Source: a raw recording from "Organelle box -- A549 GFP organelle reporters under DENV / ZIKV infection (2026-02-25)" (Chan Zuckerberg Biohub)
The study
Live A549 human lung adenocarcinoma cells, each well carrying one of five GFP-tagged organelle markers, were imaged in 3D every 6 hours on a spinning-disk confocal, in two uninfected wells, one Dengue-infected and one Zika-infected.

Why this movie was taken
It is one field of the Zika-infected well D5, part of a systematic collection (for this marker, 9 Zika, 9 Dengue and 16 uninfected fields), not chosen for what it shows. Left panel: GFP-tagged GOLGA2, a Golgi marker, as a maximum projection that may not span the whole cell depth; gamma 0.7, fixed contrast, brightest parts can saturate. Only a minority of cells on this plate appear to carry the tag. Right panel: label-free phase of the same field, one plane. No channel reports which cells are infected. Four frames, at 0, 6, 12 and 18 h after the first; filming began a few hours after virus was added, dose not given. 0.352 µm per pixel. Cells can move, divide or detach unseen between frames; bleaching, drift and focus are uncorrected. Fields of one well may overlap and are not independent replicates.

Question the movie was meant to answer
Do the Golgi marker's distribution and brightness, and the cells' shape and number, change over 18 h in a Zika-exposed well, and does any change differ from uninfected wells?

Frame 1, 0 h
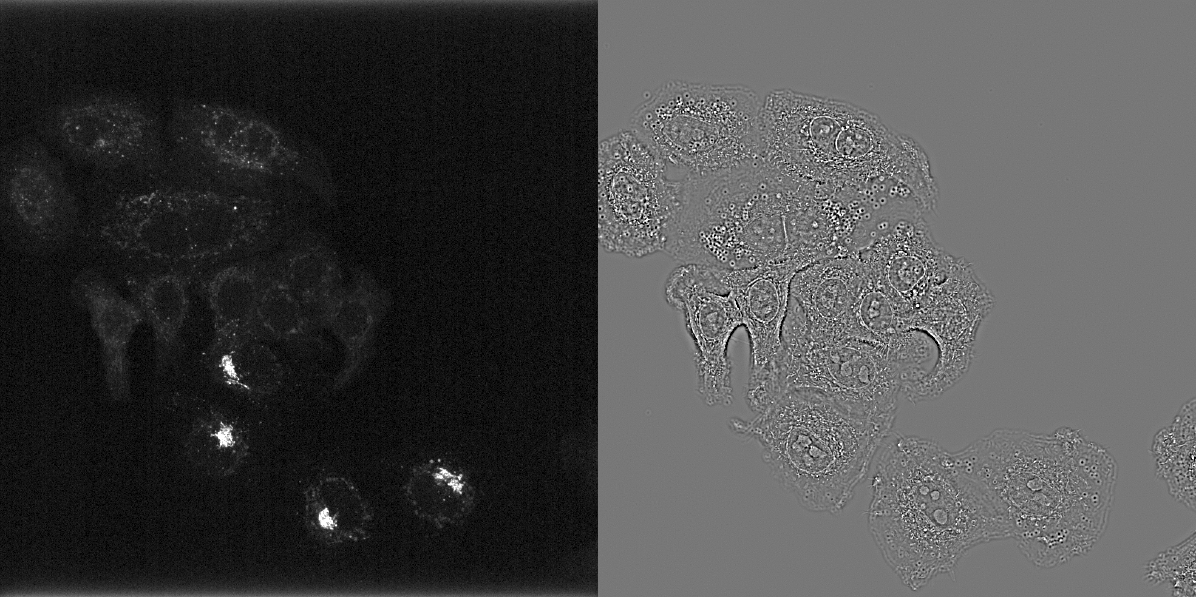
These A549 cells are lung epithelial cells growing as a loose, spread island, and the tag reports GOLGA2 (GM130), a matrix protein on the cis face of the Golgi. There it helps tether carriers arriving from the ER and link stacks into a ribbon, which dynein normally gathers along microtubules near the centrosome. Zika replicates on ER membranes, and its particles mature through the Golgi. In other work flavivirus infection can rearrange or fragment this organelle, so the experiment asks whether the ribbon, cell shape and cell number change over 18 h.

At this first time point, four cells clearly carry the tag, and each holds its Golgi as a compact, juxtanuclear cluster: elongated in the uppermost, more knotted in the next two, and slightly looser in the fourth, with a few separate puncta. That is the expected interphase arrangement, with no obvious dispersal. The other cells show only weak, grainy perinuclear signal, probably autofluorescence or very low expression, so they say little about Golgi structure.

Phase shows mostly flat, attached cells with intact nuclei and nucleoli. Several upper cells are rich in round vesicles or droplets, and some lower cells have taut, concave edges. Neither feature identifies infection, which could already be under way unseen.

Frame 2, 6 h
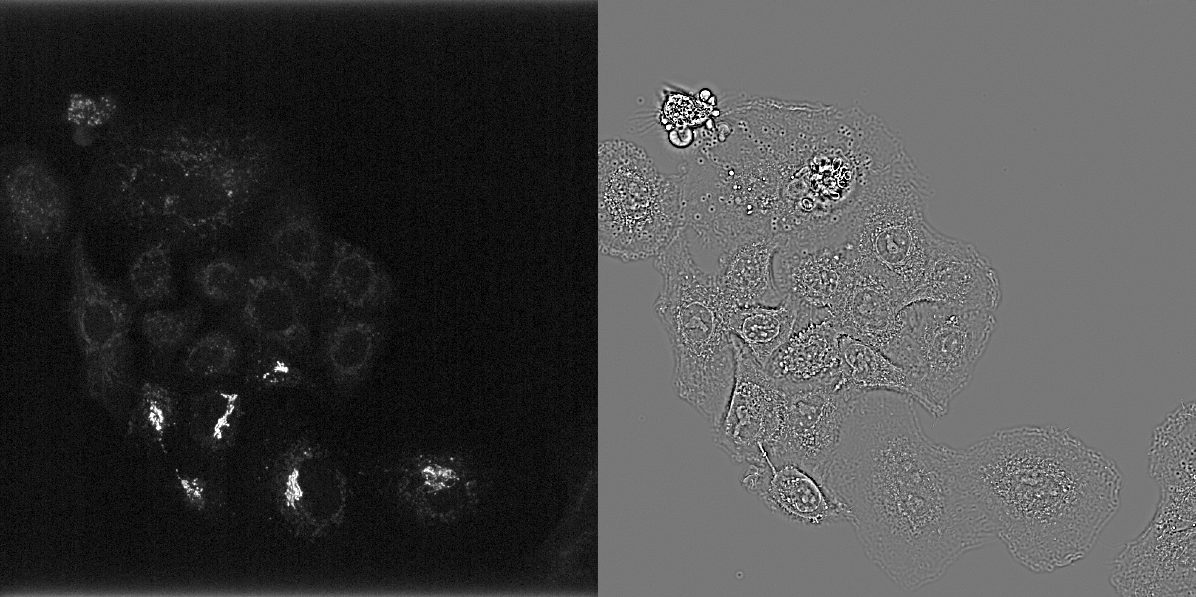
The tagged cells appear to be dividing and rebuilding their Golgi. Four bright Golgi have become six, and two of the new cells are still joined by a thin strand, with GOLGA2 puncta trailing into it from both sides, as in late cytokinesis. The most likely source is one division in each of the two upper tagged cells, though mitosis itself fell between frames. Each of the six carries a juxtanuclear Golgi again, some with outlying puncta, so the Golgi was probably dismantled for mitosis and reassembled. The untagged nuclei of the central island also rise from about six to nine, suggesting roughly three divisions among neighbours.

In the two flat lower cells, the ribbon stretches along the nucleus in one and opens into a looser network in the other, without clear dispersal.

At the top, one vesicle-rich cell has rounded and blebbed, probably dying, and its condensed granules now shine, probably with autofluorescence. The neighbour that showed two nuclei is no longer recognisable; the other large vesicle-rich cell appears to spread over its place, with a dense granular body on top. That body carries little more signal than the cytoplasm around it, unlike the dying cell, so it may be the missing cell's remains or the large cell's own vesicles gathered together. Zika, other stress or chance death could explain the loss.

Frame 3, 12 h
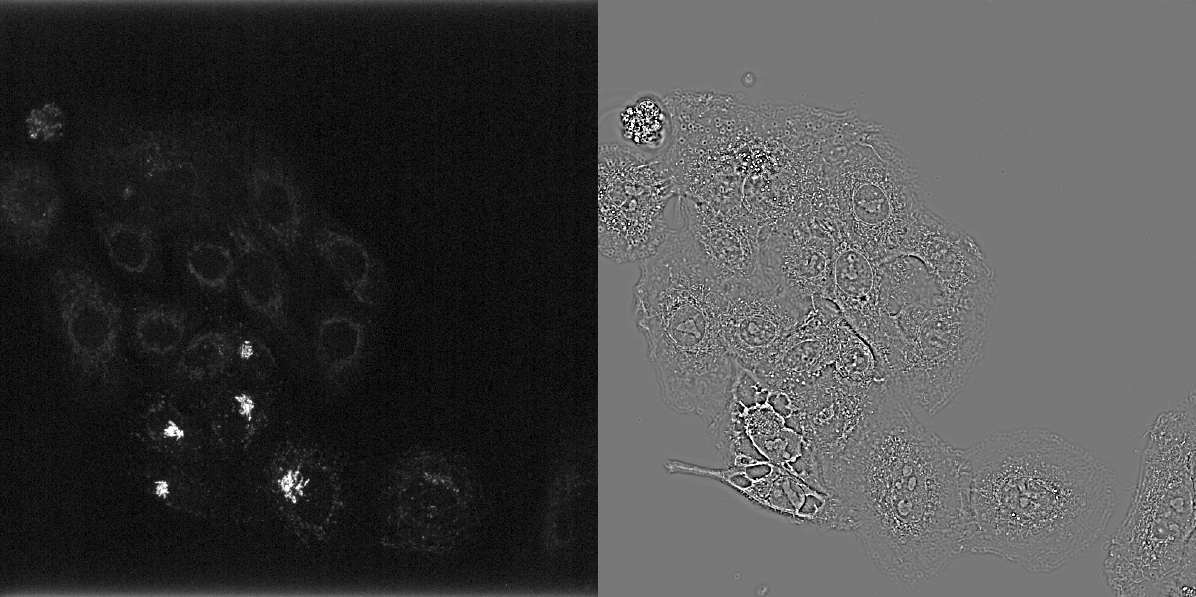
The Golgi gathers into a tighter cluster in the four recently divided cells, but not in the two flat cells that did not divide. The most elongated ribbon of 6 h shrinks from about 5 to 2.4 µm in radius and the other three daughters' Golgi by a fifth to a third, leaving compact juxtanuclear knots. The left flat cell's Golgi is rounder but frayed, and occupies the same area as before. Gathering confined to the daughters fits post-mitotic recovery, with dynein probably drawing the membranes toward the centrosome.

The rightmost flat cell has lost its compact Golgi: only faint perinuclear grains remain, although it stays spread with an intact nucleus. Dispersal, loss of the tagged protein or a Golgi outside the imaged depth could explain this; bleaching alone fits poorly, since its neighbours stay bright.

The two sister cells no longer share Golgi puncta along a strand and now show large, clear, vacuole-like spaces, with one long process extending outward. Zika can cause ER-derived vacuolation in other cells [PMC6971992], but gaps left by retracting cytoplasm or other stress are alternatives. Their Golgi stays compact nonetheless.

The blebbed cell has become a compact granular ball, supporting death. The large cell beside it is still spread, and its dense body is now a looser granular patch. The central island still has about nine untagged nuclei, so no further net gain is evident there.

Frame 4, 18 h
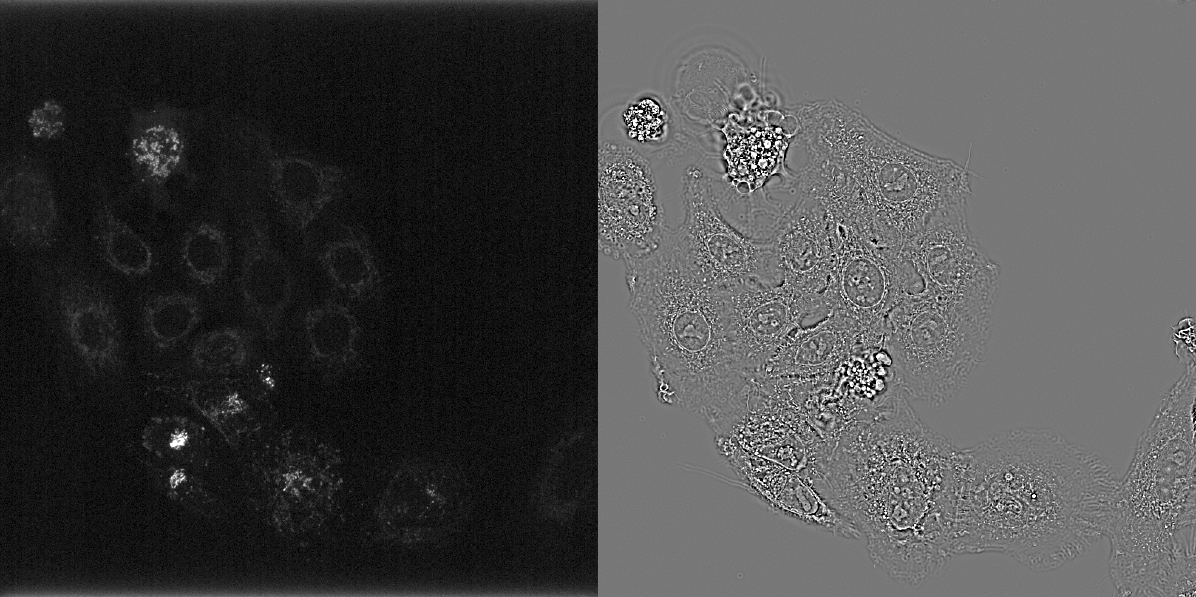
Two more cells appear to be dying, and the Golgi is loosening in some tagged cells but not others. The large vesicle-rich upper cell has collapsed into a granular, blebbed body beside a translucent balloon nearly 30 µm across, as when a dying cell's membrane fails late in death; its new grainy signal resembles that of the earlier dead cell and is probably autofluorescence. The uppermost tagged cell now lies at a blebbing granular mass, its compact Golgi reduced to separate puncta. In other work, caspases activated during apoptosis cleave golgins and the Golgi is taken apart [PMC4635215], which would fit. A further dense mass has appeared at the field's right edge, too incomplete to interpret.

The probable sister of that tagged cell has a dimmer, looser Golgi. The left flat cell's already frayed Golgi has opened into scattered puncta, and the material around its nucleus looks coarser, though both cells remain attached. The far-right flat cell has not recovered: its grains have shifted, but the signal is no stronger than at 12 h and overall slightly weaker, so its Golgi loss has lasted at least 6 h.

The two lower sister cells keep compact Golgi, have respread and lost their clear spaces; reversible retraction now seems likelier than lasting ER vacuolation. Because at least the upper of them stays as bright as before, bleaching cannot alone explain the fading elsewhere. Zika could contribute, but infection is unmarked.

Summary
GOLGA2 (GM130) helps hold Golgi stacks in a ribbon near the nucleus, an arrangement that cells must dismantle and rebuild around mitosis. At 0 h, four clearly tagged cells had mostly compact juxtanuclear Golgi. By 6 h there were six, two still joined by a thin strand, so two divisions had probably occurred unseen and both sister pairs had re-formed their Golgi. Untagged nuclei in the island rose from about six to nine and then held steady, while one vesicle-rich cell was blebbing. At 12 h, the four daughters had tightened their Golgi, the left flat cell's Golgi was frayed, and the right flat cell had almost lost its signal. The two lower sisters showed clear vacuole-like spaces but kept compact Golgi.

By 18 h these sisters had respread. The left flat cell's Golgi had scattered, another tagged cell's was dimmer and looser, and the right flat cell had not recovered. The uppermost tagged Golgi was fragmented at a blebbing mass, and the large vesicle-rich cell had collapsed. Division, Golgi remodelling and probable death all occurred within 18 h, with the evident divisions early and most of the death late.

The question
This movie answers it partly. Golgi distribution changed: mostly compact at 0 h, stretched or looser in several cells at 6 h, tight in the four daughters but not the flat cells at 12 h, and scattered or dimmer in most tagged cells at 18 h, with only the two lower sisters clearly compact. Bleaching alone does not explain the fading, because at least one lower sister kept its brightness, but changes of depth remain possible. Cell shape changed at 6, 12 and 18 h, reversibly in the lower sisters. Tagged cells rose from four to six by 6 h, then one probably died; net number across the field is uncertain because cells cross its edges and overlap.

Four fields from the two uninfected wells give a limited comparison. They contained rounded and dividing cells but no clear granular, blebbing collapse, whereas another field of this Zika well did show such bodies. Their tagged Golgi stayed clearly bright to 18 h, although some were stretched or loose, so looseness alone is not a sign of infection. The cell-covered area grew roughly 1.3 to 1.7 times there and 1.2 times here. These differences fit a Zika effect but do not establish one: infection is unmarked, starting density differs, and six tagged cells, including two sister pairs, are too few.

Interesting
1. Golgi organisation and cell shape seem uncoupled. The lower sisters deformed strikingly at 12 h with compact Golgi, whereas both flat cells lost compact Golgi while still spread, one of them lastingly from 12 h. Golgi loosening may therefore precede or be independent of visible damage. Moderate confidence; test with full-depth imaging every 10 minutes, a second Golgi marker, and viral envelope or NS3 staining afterwards.

2. The vesicle-rich cells at the top may be prone to die in this well: one blebbed by 6 h and the large one collapsed by 18 h. But a granular cell at the left edge persisted, and vesicle-rich cells in an uninfected field stayed attached through 18 h, so vesicles alone do not predict death or infection. They could be lipid droplets, lysosomes or a sign of stress. Low confidence; test with droplet and lysosome dyes plus a caspase reporter, in infected and control wells.

3. The large cell may have engulfed a dying neighbour. A dense body over it at 6 h looked less compact at 12 h, and the cell itself had collapsed by 18 h. Against this, the body lacked the bright granular signal of the other dying cells, so gathered vesicles or simple overlap could explain it. Low confidence; test with frequent 3D imaging, membrane labels and a pH-sensitive corpse dye.

